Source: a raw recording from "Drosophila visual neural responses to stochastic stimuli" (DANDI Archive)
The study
The authors altered ion channel expression in single cell types of the fly motion-detection circuit, to ask how the timing of excitatory and inhibitory inputs affects the speed tuning of the direction-selective T4 (light edges) and T5 (dark edges) neurons. Mi1 is one of the excitatory inputs to T4.

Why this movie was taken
It is one of many recordings, not chosen for what it shows. By its label (T4T5_GC6f_Mi1) it is a genetic control: Mi1 driver, no manipulation. Optic lobe of a living female, two-photon imaging (930 nm); T4 and T5 express GCaMP6f, brighter when calcium rises. Left: fluorescence, fixed contrast. Right: dF/F against each pixel's 25th percentile in this clip, -45.9% (black) to +467% (white). First 780 of 11199 raw frames, 4 averaged per frame: 195 frames, about 0.31 s apart, 0 to 59.69 s, assuming 13 Hz (the series header says 3 Hz, taken as an error). Smoothed 1 px; frames apparently already motion-corrected, so black margins or jumps may occur. No scale. Visual stimuli were used, but their content and times in this clip are not stored; horizontal stripes or uniform flicker are probably stray stimulus light.

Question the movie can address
Where and when, if at all, does the calcium signal change during this minute in an unmanipulated control fly?

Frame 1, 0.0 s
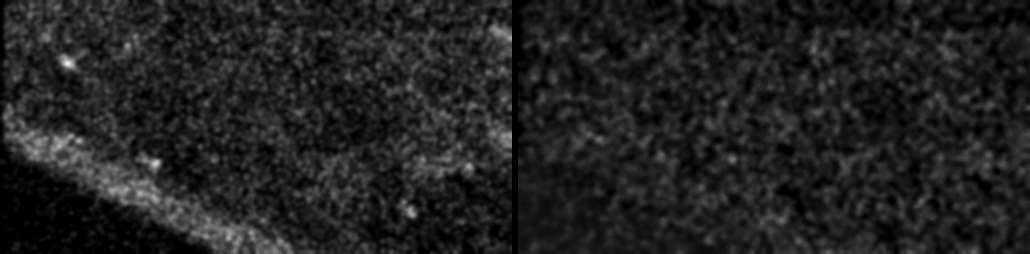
T4 and T5 neurons give the fly its first direction-selective motion signals. From other work, T4 dendrites lie in the innermost medulla layer, where they read moving light edges by comparing excitatory inputs, such as Mi1 and Tm3, with inputs that are delayed or inhibitory and come from neighbouring points in visual space. T5 does the same for dark edges in the first lobula layer. Both send axons to the lobula plate, where four layers each carry one preferred direction. Calcium entering an active T4 or T5 cell makes GCaMP6f brighter, with a decay of a few hundred milliseconds that blurs fast events. This fly carries the Mi1 driver but no channel manipulation, so its circuit timing should be normal, the baseline against which altered Mi1 is judged.

At the start, the T4/T5 processes appear to be at rest. Resting GCaMP6f outlines a dense, sharply bordered band of neurites, probably one neuropil layer though I cannot say which, beside a broad, dimmer territory that may be lobula plate terminals. A few bright puncta could be neurite swellings or cross-sectioned processes. The dF/F map shows only fine, scattered grain, in the close-up too, with no layer or cell-sized patch active above noise.

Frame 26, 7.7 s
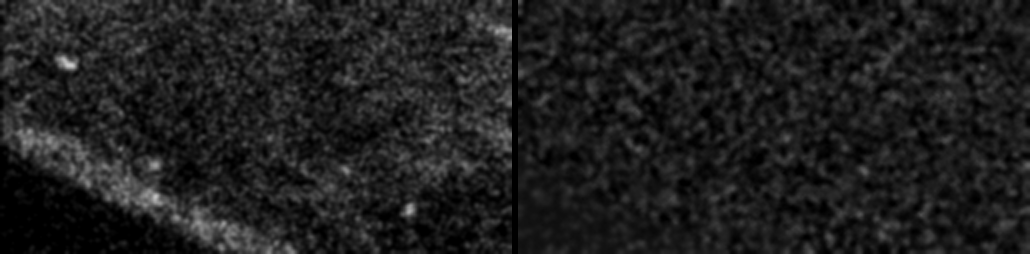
The T4 and T5 neurons stay at rest through these first eight seconds. Neither the dense neurite band nor the broader, dimmer territory shows a calcium rise that holds together across a layer or cell-sized patch. The dF/F grain reshuffles from one moment to the next, as photon noise would in dim resting GCaMP6f.

The bright puncta keep their places beside the band and in the dimmer territory while flickering slightly, so they are probably lasting structures, such as swellings or processes cut in cross-section, rather than brief calcium events.

In other recordings, T4 and T5 have low resting calcium and respond weakly to still scenes or uniform light, because their inputs must arrive in the right order to drive them well. The quiet here would fit a blank or static screen, but without the stimulus record that is a guess. Weak or very brief responses in single neurites could also be lost in the noise.

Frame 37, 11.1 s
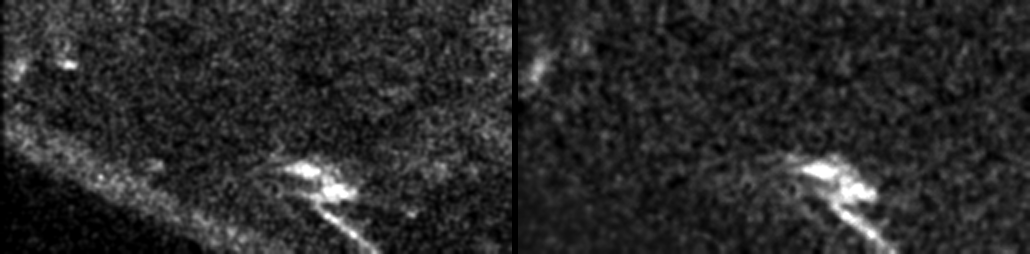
The quiet ends at two separate places. From 8.9 to 9.8 s one end of the dense band brightens weakly and diffusely, by about 70% dF/F, and it is back near rest by 10.8 s. I call this the band's far end, because the stronger response starts beside the other, near end. A thin neurite beyond the far end lights up at 10.2 s and stays raised.

Beside the near end, one neuron, or a few neighbouring ones, now has a large calcium rise while most T4/T5 processes stay near rest. The active structure is a thin neurite that opens into a compact, lumpy arbor inside the dim territory. It looks like an axon reaching its terminal, though a dendrite is possible. A faint branched rise along much the same path at 9.8 s had nearly faded by 10.5 s. By 11.1 s GCaMP6f was near the top of the dF/F scale, so the main rise took about 0.6 s or less. Because the band and main puncta hold their places, tissue movement is unlikely to explain the flare.

Such local activation would fit an edge crossing a small receptive field, but spontaneous activity, or a non-T4/T5 cell labelled by the driver, remains possible.

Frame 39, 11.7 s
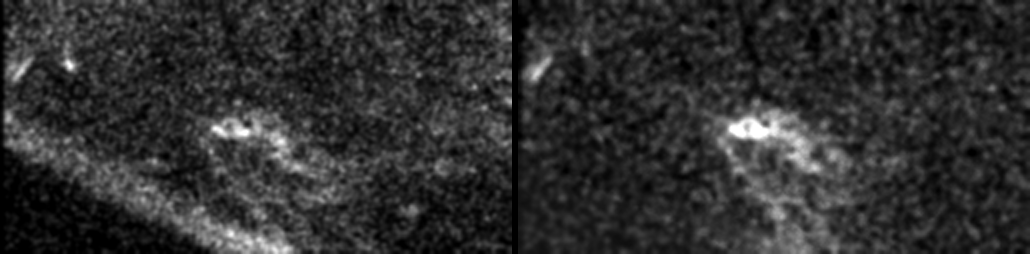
The calcium rise now moves from one patch of neurites to the next, so several T4/T5 neurons are probably being activated in turn. From 11.1 to 11.7 s the GCaMP6f peak steps roughly parallel to the dense band, toward its far end, leaving behind arbors that dim but stay above rest. The first neurite fades as a second, roughly parallel one lights up faintly at 11.4 s, weakening my idea that a single neuron might explain the event. The fading is consistent with indicator decay after each cell's brief response.

T4 and T5 terminals are known to map visual space across each lobula plate layer, so an edge sweeping past neighbouring points in the visual field would produce such a procession. That is my favoured guess, although spread through one larger arbor remains possible.

Beyond the band's far end, a separate thin neurite stays bright and sharpens. The end of the band nearest the procession, or neurites beside it, also brightens weakly and diffusely at 11.7 s.

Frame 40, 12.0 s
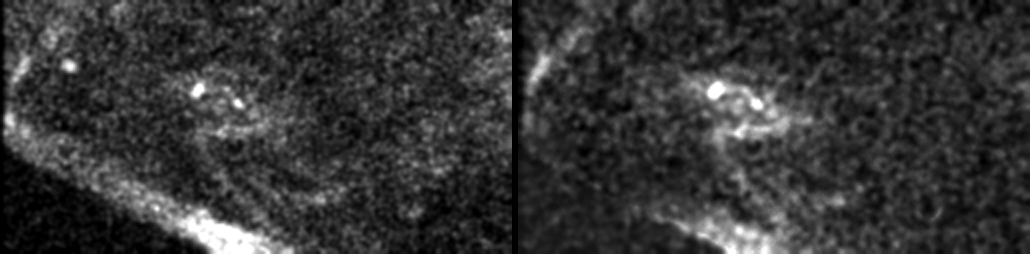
The calcium response now includes the dense band itself, so many neurites are probably active together rather than a few isolated cells. The end of the band nearest the procession climbs to the top of the dF/F scale within about 0.3 s, and its lit stretch tapers along the band toward the far end. The weak glow there at 11.7 s was probably the start of this rise. If the band is a T4 or T5 dendritic layer, it may be a group of neighbouring columns receiving strong, well-timed excitation, though the frame edge cuts off part of the active zone.

In the dim territory, the peak steps on again, farther from the band and toward its far end, now as two compact swellings, while the arbor that peaked at 11.7 s fades to a thin remnant. This continued, directional handover strengthens the idea of successive terminals following a moving edge. Beyond the band's far end, the active neurite now extends as a longer, curved line.

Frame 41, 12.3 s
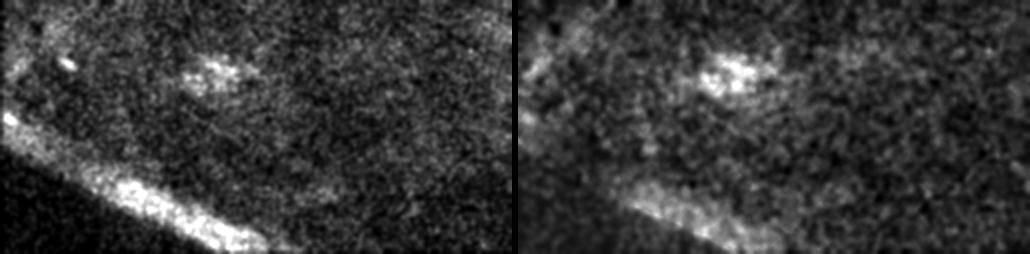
The calcium response now travels along the dense band as well. Its brightest stretch shifts toward the far end within about 0.3 s, while the end that peaked at 12.0 s falls well below the top of the dF/F scale. If the band is a T4 or T5 dendritic layer, neighbouring columns are probably being recruited in turn. Activity moves toward the far end both here and, earlier, among the presumed terminals, which fits one moving edge crossing a shared map of visual space.

In the dim territory, the two compact swellings and the thin neurite beside them give way to a broader, granular patch slightly farther from the band. That looks like several fine terminals active together rather than one cell. The swellings vanish quickly, even for GCaMP6f decay, so a slight focus shift may contribute, although the band's outline barely moves.

Beyond the band's far end, the curved neurite breaks up as a single line, but calcium in the neurites around it goes on rising and the band's far tip brightens too. Other cells there are probably joining as the first one declines.

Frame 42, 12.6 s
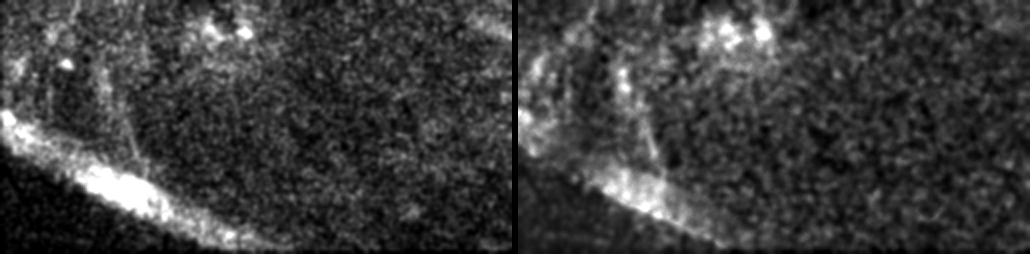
Excitation keeps moving along the dense band. Its GCaMP6f peak shifts again toward the far end, while the stretch nearest the near end, bright at 12.3 s, falls back. A second step in the same direction strengthens the idea that neighbouring columns are being recruited in turn.

A thin neurite has now lit up from the band's edge, beside the active stretch, and runs into the dim territory. It probably belongs to an activated cell linking the two. That supports reading the band as a T4 or T5 dendritic layer and the neurite as an axon or connecting fibre, though a chance crossing is possible.

The presumed terminals that were active fade as two lumpy clusters brighten, mainly farther from the band this time. A steady punctum nearby argues against sideways tissue movement.

Beyond the band's far end, several neurites brighten further, and the far end itself has climbed to more than 200% dF/F at its tip, ahead of the main travelling peak. That end therefore carries a separate group of responding cells as well.

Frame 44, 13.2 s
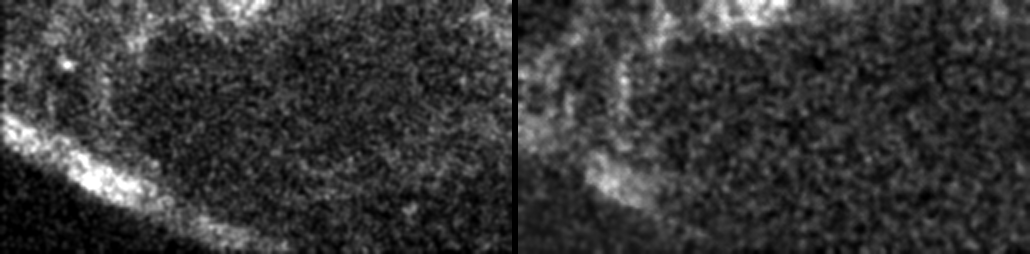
The travelling response in the dense band makes one more step and then starts to decline. At 12.9 s GCaMP6f is still climbing in the stretch ahead of the earlier peak while it falls behind, so more columns joined on the far-end side. Together with the earlier steps, this makes a nearly even advance along the band, as a steadily moving edge would produce. By 13.2 s every part of the band is dimming and the remaining patch is shorter and weaker, so no further columns are being recruited.

The neurite beside the active stretch breaks into separate patches at 12.9 s and then fades to a faint strand. The lumpy clusters brighten and broaden at 12.9 s, and by 13.2 s activity remains mainly farther from the band, partly cut off by the frame edge. Terminals are probably being handed over in the same order as the band's columns.

Beyond the far end, a long, thin neurite lights up at 12.9 s and gives way to diffuse signal by 13.2 s, another brief, local response. The rest of the dim territory stays quiet.

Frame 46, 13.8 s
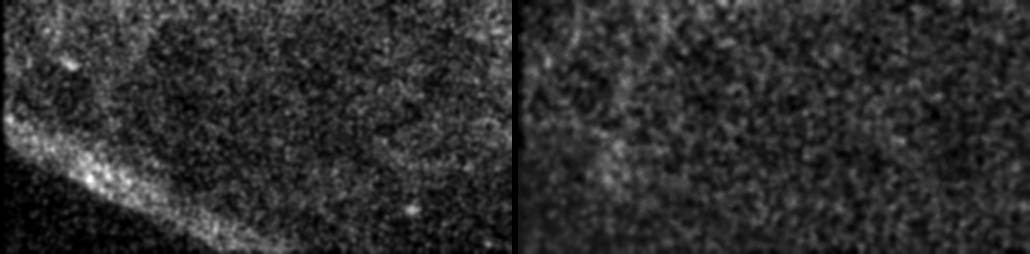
The response is ending in both the dense band and the presumed terminals, but the band keeps its calcium longer. Its active patch fades in place, with no columns farther along joining in. At 13.8 s the stretch that was active last still stands about 100% dF/F above rest, roughly half its 13.2 s level, so part of the band's glow is calcium still being cleared as well as dense resting GCaMP6f.

The terminals farthest from the band, brightest at 13.2 s, lose most of their signal by 13.5 s, and the fine neurites between them and the band break up and fade. Such a steep drop is quick for indicator decay alone, so a small focus shift may contribute. A slight sideways shift is visible, but the persistent puncta and band argue against large movement.

Excitation has probably stopped, perhaps because an edge left this part of visual space or the stimulus ended. Activity beyond the band's far end has also largely subsided.

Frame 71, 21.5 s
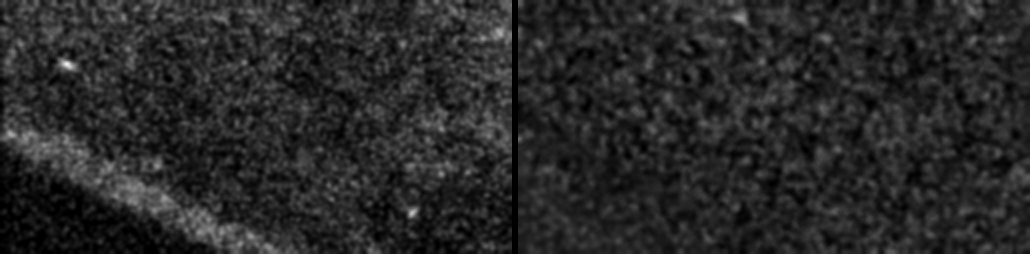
The T4/T5 neurons finish returning to rest and then stay quiet for several seconds. The last calcium in the dense band clears slowly: its GCaMP6f signal is still slightly raised at 15.1 s and reaches a steady, dimmer level by about 16.3 s. This tail probably reflects calcium clearance and indicator unbinding after strong activation, with no sign of new columns being recruited.

From 16.3 to 20.3 s neither the band nor the presumed terminals rise above noise, much as before the first response. The lasting puncta persist, so their brightness does not depend on that response. A pause between stimuli, or motion elsewhere in visual space, could explain the quiet, but very brief responses could be missed.

At 21.5 s a small spot brightens in the dim territory, far from the band. It may be a neurite beginning to respond, but one frame cannot separate that from noise.

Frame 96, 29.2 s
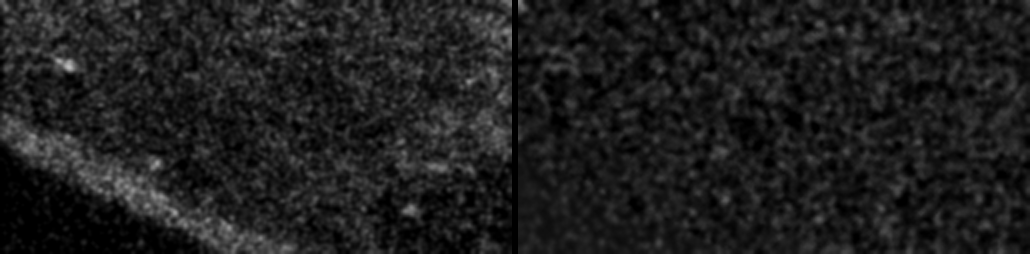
A second, weaker sweep now passes through the presumed terminals, this time with almost no response in the dense band. A short, thin neurite near the band's near end flares at 22.8 s, and the active patch then moves on in each successive frame, through the middle of the dim territory at 23.7 to 24.3 s, to a cluster farthest from the band by 24.9 to 25.5 s, where the frame edge cuts it off. All are back at rest from 25.8 s.

The patch follows the same track, in the same direction and at about the same pace as the first response, roughly 12 s after it. Neighbouring T4/T5 terminals are therefore again activated in order, which separate chance events would not do, and an edge moving the same way across visual space is a good explanation.

The band stays within noise apart from a slight rise at its near end at 23.7 s. In other work T4 and T5 share the lobula plate layers but keep their dendrites apart, T4 in the medulla for light edges and T5 in the lobula for dark ones (PMC5582866). A guess is that the band holds the dendrites of only one type, and that this sweep drove the other; a weaker stimulus could also explain it.

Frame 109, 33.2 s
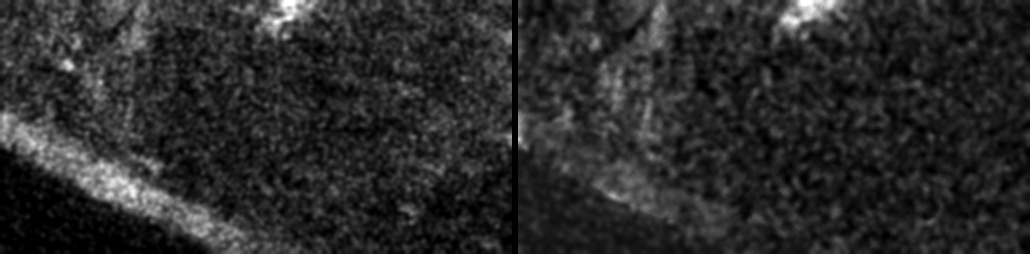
A third round of T4/T5 activity begins after several seconds of rest, and this time the dense band takes part from the start. Up to 32.3 s nothing coherent rises above noise. At 32.6 s the band's far half brightens weakly and diffusely, and by 33.2 s the rise is stronger and reaches past the middle toward the near end, though well below its first-response peak. A thin bright rim on the band's outer border is probably slight tissue shift, but the brightening across its width is calcium.

Several fine neurites between the far half of the band and the dim territory are also raised by 33.2 s. A compact cluster farthest from the band appears at 32.9 s and is near the top of the dF/F scale at 33.2 s, close to where the second sweep ended. If the band is dendritic, its early rise fits input arriving before the axons and terminals respond, but sequential stimulation of different cells would look similar. The broad, shallow band signal may mean many weakly driven neurites, while the cluster is probably a few strongly driven terminals.

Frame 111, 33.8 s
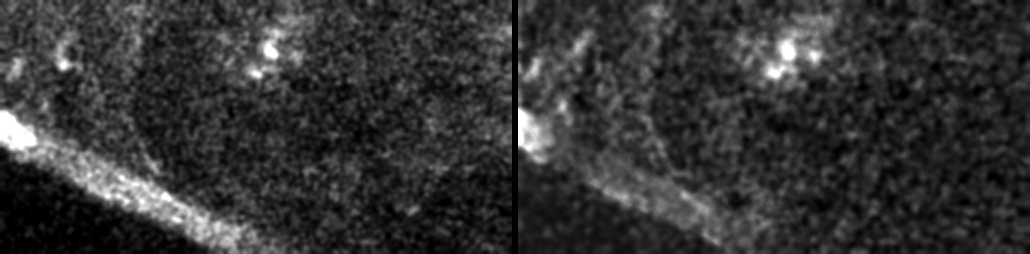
Excitation advances along the dense band toward its near end, while activity among the presumed terminals steps toward the band. The tip of the band's far end climbs from about 70% at 33.2 s to about 290% dF/F at 33.8 s, a compact patch at the frame edge. Over the same interval the stretch beyond the middle, on the near-end side, roughly doubles to about 145%. If the band is dendritic, a few columns at the far tip are strongly driven while a weaker front moves on through the rest.

The cluster farthest from the band breaks into a granular patch at 33.5 s, then three compact swellings closer to the band at 33.8 s, its original site dimming. The band and a lasting punctum hold their places, so this is probably a handover between terminals, not sliding tissue. It runs opposite to the first and second sweeps, as an edge moving the other way would, though that cause is a guess.

A fine strand beside the band peaks at 33.5 s and fades, while short neurites near the band's far end brighten.

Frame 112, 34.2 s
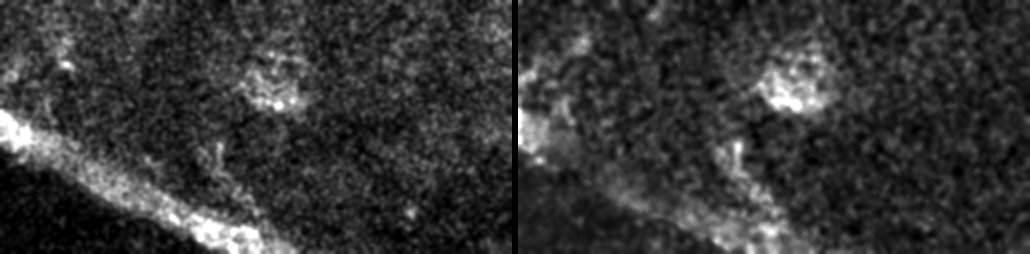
Excitation now reaches the dense band's near end, where GCaMP6f brightens to about 200% dF/F, while the far tip dims but stays raised and the middle falls back. The stretch just before the near end had its own rise at 33.8 s, so the activity swept along at least this half of the band, opposite to the first response, rather than jumping between two groups. The far half rose almost together, and its bright tip may be separately driven cells.

A forked, beaded neurite lights up from the band's near end into the dim territory, stopping short of the active terminals. Like the neurite at 12.6 s, it arises beside an active stretch, which supports a link from dendritic layer to axon, although the plane does not show it reaching a terminal.

The three swellings give way to a wider, mesh-like patch closer to the band, continuing the inward handover. This track runs beside the one used by the first two sweeps, not over it, and carries activity the other way. Neighbouring lobula plate layers prefer opposite directions in other work (layers 1 and 2, or 3 and 4, PMC5582866), so two such layers are a likely reading. Lasting puncta barely move, so sideways tissue shift does not explain the offset.

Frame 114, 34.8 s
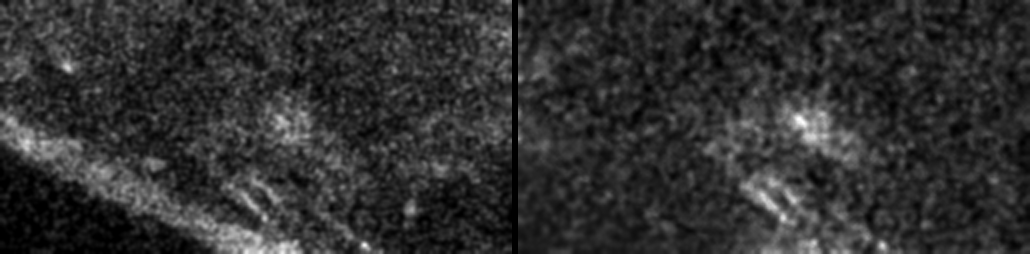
Neighbouring T4/T5 neurites are excited in turn beside the dense band's near end, as the rest of the third response declines. The forked neurite gives way at 34.5 s to a longer, straighter strand with a fainter parallel one. By 34.8 s two short parallel strands are active farther along, with another faint one beyond. Such spacing would fit axons of adjacent columns, and their order matches the band's own sweep toward this end, which favours a travelling stimulus.

The presumed terminals continue the inward handover: the mesh-like patch becomes a compact cluster closer to the band at 34.5 s, then a weaker one closer still, with faint activity spreading toward the strands. Lasting puncta hold their places, so tissue drift does not explain this.

The band's far tip has lost most of its rise by 34.8 s, while the near end peaks last, at about 34.5 s, and is still strongly raised at its edge. Excitation has probably left the first columns, though indicator decay blurs when.

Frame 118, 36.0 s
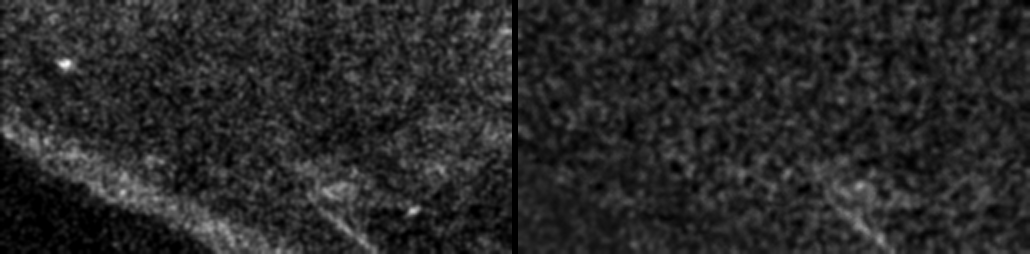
The third response hands over once more and then collapses, leaving one neurite weakly active. By 35.1 s the two parallel strands have faded and the strand beyond them, faint at 34.8 s, is brighter. The presumed terminals' cluster gives way to short, bar-like swellings closer to this strand. Strands and terminals step the same way, past the band's near end, which further favours a travelling stimulus over separate groups.

By 35.4 s nearly all of this calcium signal is gone and the band is close to rest. That drop is steep for GCaMP6f decay, and lasting puncta sharpen from 35.1 s, so a small focus change probably contributes.

The remaining strand is still slightly raised at 35.7 and 36.0 s and seems to lead into a faint, looped arbor, close to where the first response began. This looks like an axon meeting its terminal, supporting the proposed link, though overlap is possible. Its lingering signal could be continued weak drive, slow calcium clearance or better focus on that neurite.

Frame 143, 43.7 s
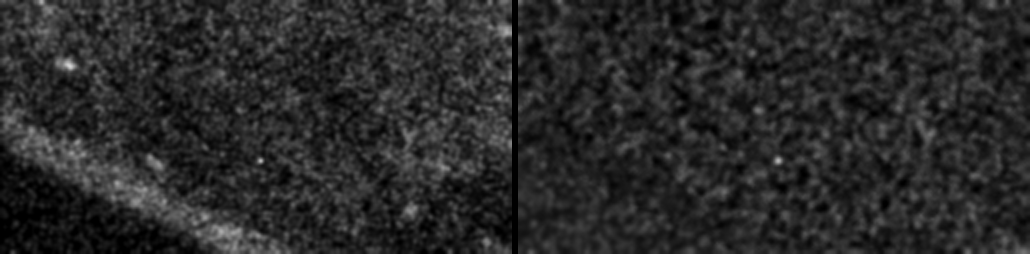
A fourth, smaller T4/T5 response comes and goes in one place, and the circuit then rests. The strand and looped arbor left from the third response are quiet by 36.6 s. At that moment a compact, elongated patch in the dim territory, beside a lasting punctum near the band's far end, starts to rise; it peaks at about 37.2 s. The far half of the band rises diffusely about 0.3 s behind it, to about 75% dF/F, while the rest of the band stays near rest.

This activity lies at the opposite end of the band from where the third response finished, so it is probably a new event rather than the same sweep continuing. A band patch and the processes facing it being active together fits matched positions in visual space. Neither patch moves along. The band does not lead, so these neurites need not be driven by the dendrites seen here, if dendrites they are.

At 38.5 s only two faint, slender strands remain at the patch, probably individual neurites with calcium still clearing. From about 39.4 to 43.7 s nothing coherent rises above noise, which would fit another pause between stimuli.

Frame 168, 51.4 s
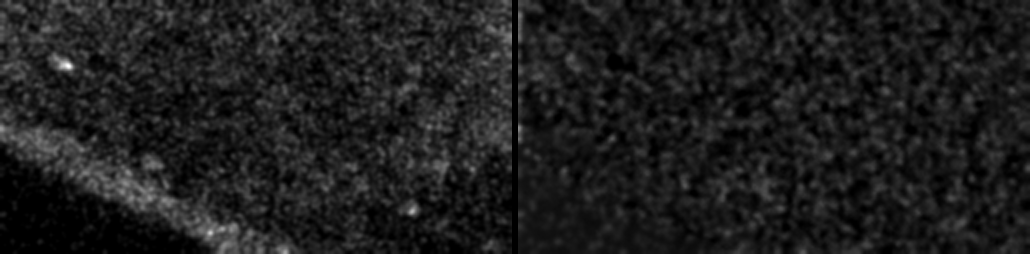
A fifth T4/T5 response passes through as a sweep of presumed terminals, again with little from most of the dense band. After rest through 45.2 s, a cluster farthest from the band lights up at 45.5 s. Activity then steps toward the band and its near end frame by frame, reaching a pair of short neurites at 47.1 s and a small one beyond the near end at 47.4 to 47.7 s. A weaker, curved strip extends to both sides at 45.8 to 46.5 s, perhaps many lightly driven terminals in one lobula plate layer.

The direction and much of the track match the third response, about 12 s earlier, so an edge moving that way again is a good explanation. The band beside this track stays at rest, as in the second sweep, so dendrites in that stretch did not drive these terminals. Input from a separate dendritic layer outside this plane, perhaps that of the other cell type, fits better.

Only the band's far end rises, to about 95% dF/F at 47.4 to 47.7 s, as the sweep ends at the other end. It is back at rest by 48.6 s. From 49.5 to 50.5 s a few neurites beside a lasting punctum near the far end are weakly active, and by 51.4 s nothing coherent remains.

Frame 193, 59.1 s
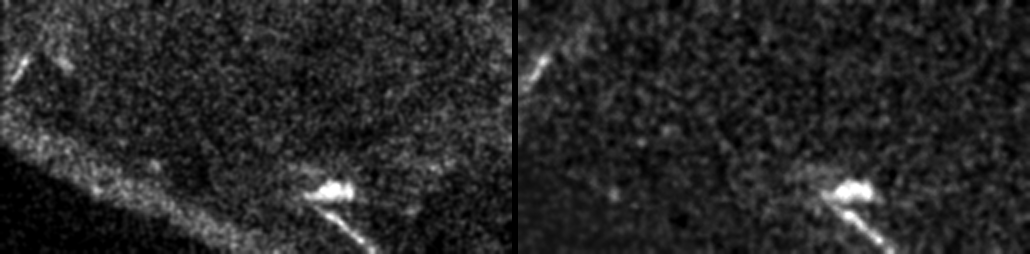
A sixth T4/T5 response begins after about eight seconds with little activity, and it is following the first one step by step. The band's far end starts to rise at 56.6 s, peaks at about 140% dF/F at 57.2 to 57.5 s, weakening along the band, and is back at rest by 59.1 s. Faint strands rise near a lasting punctum in the dim territory at 57.2 to 57.8 s, and a thin neurite beyond the far end from about 58.5 s. The diffuse band rise probably means many weakly driven neurites.

At 59.1 s one neurite beyond the band's near end is strongly active, running straight in from the frame edge and meeting a compact, lumpy swelling. This is the clearest picture yet of what looks like an axon joining its terminal, probably of a single cell.

The far end, the neurite beyond it and this axon-like strand lit up in the same order, at the same sites, between 8.9 and 11.1 s, about 48 s earlier. Spontaneous activity would hardly repeat so closely, so the same visual stimulus has probably returned and is driving the same cells.

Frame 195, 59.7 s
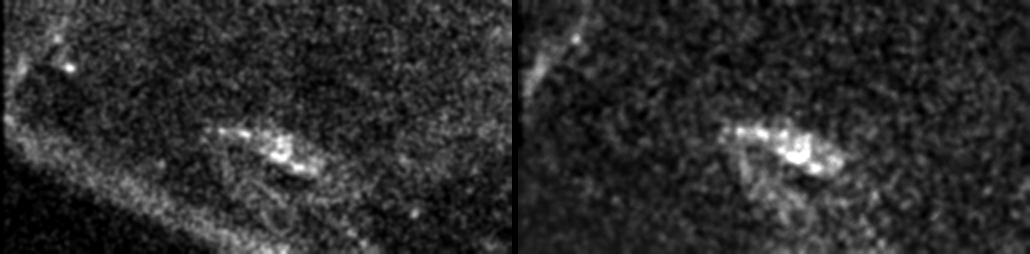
The sixth response is handed between neighbouring neurites, as the first one was, so it was not the single cell I favoured at 59.1 s. By 59.4 s the straight neurite dims, a faint parallel one appears, and the strongest calcium moves to a larger, lumpy patch where a weak glow lay before. By 59.7 s both strands have almost gone. Activity has moved on again as a beaded, granular arc, probably several fine terminals, with weaker, mesh-like signal between it and the band. The lasting puncta barely move, so sliding tissue is unlikely, though a small focus shift could alter the fine detail.

These steps run roughly parallel to the band, away from its near end and toward its far end, in the same direction as the first response, and the active sites largely match those at 11.4 and 11.7 s. The same T4/T5 cells are probably being driven in the same order by a repeated edge.

The band's near end is just starting to rise at 59.7 s, as it was at 11.7 s, so the band may be about to join. The separate neurite beyond the far end stays raised and becomes a longer, more diffuse streak. The clip ends with the terminals still active.

